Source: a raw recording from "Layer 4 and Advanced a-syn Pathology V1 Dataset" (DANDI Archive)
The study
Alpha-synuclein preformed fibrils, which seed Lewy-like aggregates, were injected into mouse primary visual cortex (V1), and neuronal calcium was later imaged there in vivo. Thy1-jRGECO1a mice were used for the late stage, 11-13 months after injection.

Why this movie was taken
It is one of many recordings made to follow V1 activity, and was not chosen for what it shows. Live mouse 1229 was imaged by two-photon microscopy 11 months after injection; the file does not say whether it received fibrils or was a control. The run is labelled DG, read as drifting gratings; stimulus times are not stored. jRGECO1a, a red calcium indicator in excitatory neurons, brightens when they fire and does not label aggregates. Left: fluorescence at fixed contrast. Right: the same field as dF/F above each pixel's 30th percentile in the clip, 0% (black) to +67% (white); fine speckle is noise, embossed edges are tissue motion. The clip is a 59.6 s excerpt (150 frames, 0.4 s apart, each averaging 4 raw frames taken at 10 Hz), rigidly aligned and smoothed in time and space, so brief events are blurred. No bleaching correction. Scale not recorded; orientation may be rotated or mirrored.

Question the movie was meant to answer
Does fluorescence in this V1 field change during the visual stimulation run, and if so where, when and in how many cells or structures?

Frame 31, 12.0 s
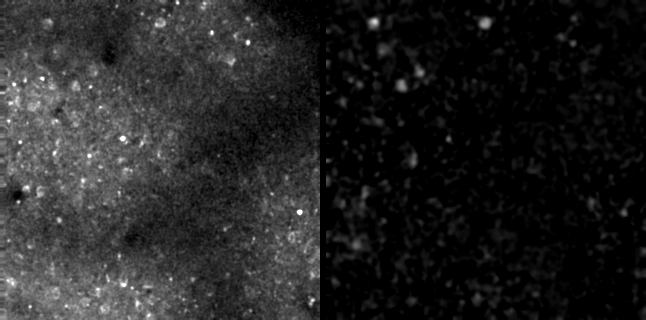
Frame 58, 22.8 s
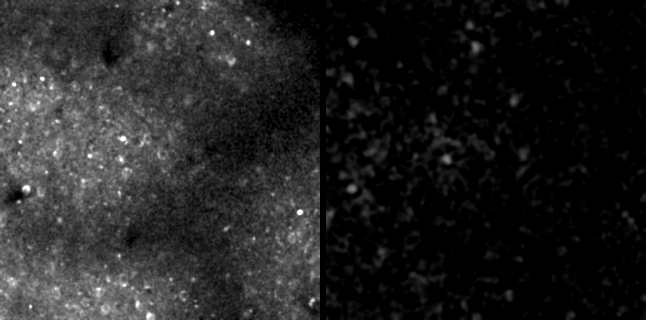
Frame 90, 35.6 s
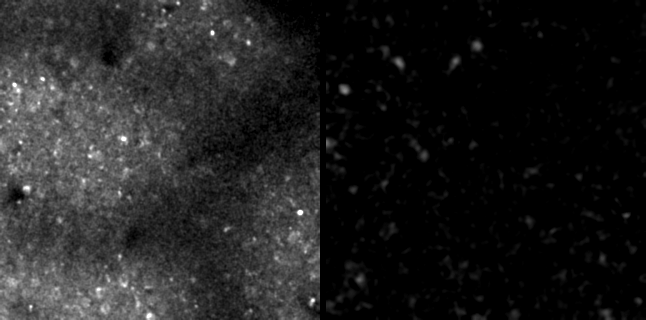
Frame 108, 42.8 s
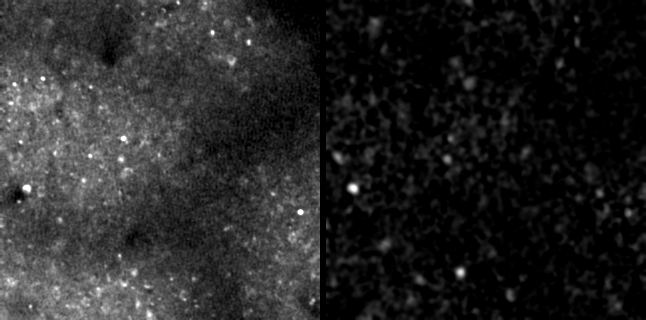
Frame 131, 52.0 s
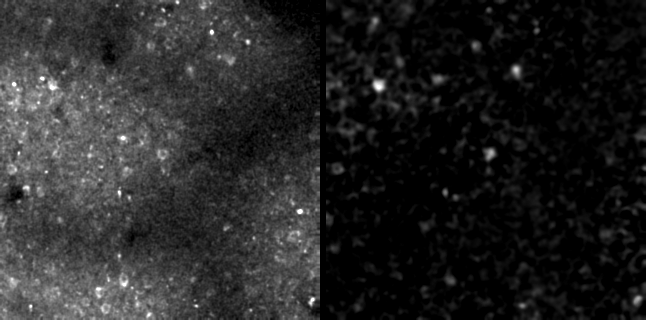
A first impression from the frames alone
A perivascular body brightens in bouts near many shared rises, but only after the first tissue displacement. The kymograph through this body shows almost nothing there before about 13 s. Bouts then appear near 17.6, 21.6, 25.6, 27-31, 37, 40-46 and 50 s, with gaps around 32-35 s and after 46 s. Many coincide with field crests, yet the rise is far larger than in the surrounding tissue. The signal reaches farther along the sampled line near 25.6 and 45.6 s, and at 45.6 s a dark notch lies beside the bright body, so part of the change is movement. A different spot beside the hole lit at 4.0 s. One guess is that stimulus-evoked vessel dilation pushes a bright cell into focus; others are a perivascular neuron with prolonged calcium, or a depth change left by the 14-16.8 s displacement. Neurovascular coupling is established, but no vessel diameter has been measured here.

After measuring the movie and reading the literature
A nerve cell beside a vessel fires in bouts
A cell body touching a blood-vessel-like hole in mouse visual cortex stays quiet for 13 seconds and then lights up repeatedly; the same cell also lights up in bouts in a second recording, and the measurements fit ordinary nerve-cell activity rather than a widening vessel pushing the cell into focus.

What could not be tested comes first. There is no calcium-insensitive channel, z-stack, vessel dye, stimulus time or running record, so calcium and its cause are inferred. The test of a movement link failed in the main movie.

The body beside the dark hole is real, and always there. It is a soma-sized structure touching a vessel-like hole, dim but visible from the first frame. For about 13 s its brightness barely changes. It then brightens in five bouts, roughly doubling its excess over nearby tissue, and falls back between them. The bouts are plain in the fluorescence panel, so the dF/F step did not make them, though its clipped baseline exaggerates the early emptiness.

The suggested mechanism is not supported. If a widening vessel pushed the cell into focus, the hole should be larger in bouts. It is slightly smaller in both recordings, although the measurement reads an artificial 10% widening. If the displacement at 14-16 s had left the cell in better focus, its resting level should have stepped up; the gaps are as dim as before.

The strongest evidence is a second recording of the same mouse, whose field overlaps this one (match r=0.97). The same cell fires in bouts there: one of one movie where it could be found. Epochs with similar image displacement show it dim or bright. In the displaced or later windows, 22 of 23 and 20 of 23 inactive bright spots dim, while this cell brightens far beyond any such spot's usual range. Focus alone does not do that, though motion must still contribute something: even random inactive sites share changes between the recordings.

What drives the bouts is open. In the second recording 74% of bout frames lie in or just after displacement, in a quarter of the time. In the main movie the share is 40% in 39% of the time, no more than chance, and the longest bout starts outside those windows. A movement or arousal effect is therefore possible but unproven. The field pulses every 4.0 s in five of six movies, plausibly the stimulus cycle; this cell hardly follows that rhythm, and its peaks meet field crests no more than chance allows.

The best reading is an ordinary excitatory neuron lying against a vessel. Bout-like, state-dependent activity of V1 neurons is established, and one cell says nothing about vessel-adjacent cells in general or about fibrils. The dataset record does not mention it, and no paper from the dataset was found.

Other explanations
1. Vessel dilation pushes a bright cell into focus (first reader's guess), about 3%. AGAINST: hole radius in bouts is smaller, not larger: 8.94 px against 9.24 quiet (main); 10.37 against 10.81 (second). A synthetic 10% widening reads +0.48 and about +0.6 px. Hole area is unrelated to brightness after 16.4 s (r=-0.06, p=0.82). LIMIT: no dye; brightness of the surround affects the edge; core brightness of the hole does follow the body (r=0.37, p=0.03), as background does.

2. Depth or lateral motion alone, about 8%. FOR: the image never fully returns to its earlier state; brightness lags displacement in the second recording; random inactive sites share motion-like changes between recordings (rho 0.32); the displacement score does correlate with brightness in the main movie, negatively (r=-0.33 to -0.34, p=0.03). AGAINST: four displaced epochs with mutually similar image change (r 0.51-0.66) show body excess of 37, 61, 72 and 27; two later epochs with r=0.66 show 85 and 39. The cell is dim at the height of the largest displacements (15 s main, 50 s second), and inactive bright spots change the opposite way.

3. Lasting depth change left by the 14-16.8 s displacement, about 2%. AGAINST: gap levels return to the earlier value.

4. Non-neuronal perivascular cell, about 5%. Constant autofluorescence would not give such bouts; ectopic expression cannot be excluded.

5. Within the calcium reading: visual drive or spontaneous firing with no movement link, about 60%. FOR: the movement test fails in the main movie, and stimulus identity may vary between 4 s cycles. AGAINST: the clear association in the second recording; weak 4 s power. Stimulus times are not stored.

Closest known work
PMC5289925 (passages opened), the nearest: V1 excitatory neurons tracked over 14 days; 88.8% significantly correlated with locomotion, with cell-by-cell modulation consistent between sessions. Same: bout-like V1 activity with cell-specific, state-related modulation. Differs: running measured there; here only tissue displacement, one cell, two recordings. Nothing is left as new except that this cell touches a vessel, for which no effect was tested.
PMC5030095 (passages opened): locomotion raises calcium transients in V1 excitatory neurons during visual stimulation; 47% responsive. Differs likewise.
PMC7318612 (passages opened): axial shifts of several microns in behaving mice create false signals in V1 boutons; larger structures change less. It is the depth rival.
PMC8643497 (passages opened): cortical imaging after striatal alpha-synuclein seeding; my search words occurred only in its reference list.
PMC8294852 (abstract only): calcium in mural cells, in a mural-cell line; this indicator line is neuronal.

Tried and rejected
- Vessel dilation: hole not larger in bouts in either recording, with a synthetic-dilation control. First radius attempt in the main movie gave NaN and was redone.
- Displacement score and image correlation as a depth proxy: do not explain brightness.
- Movement link: holds in the second recording, fails in the main one (p=0.56 and 0.10).
- Between-recording modulation correlation as evidence of stable movement tuning: withdrawn, since random inactive sites give almost the same (0.32 against 0.38).
- 4 s locking of the body: weak, although the field's best period is 4.0 s in 5 of 6 movies.
- Body peaks against field crests: p=0.19.
- 13-month movie: no registration, best r=0.27.
- Literature on activity of vessel-adjacent neurons: none found.

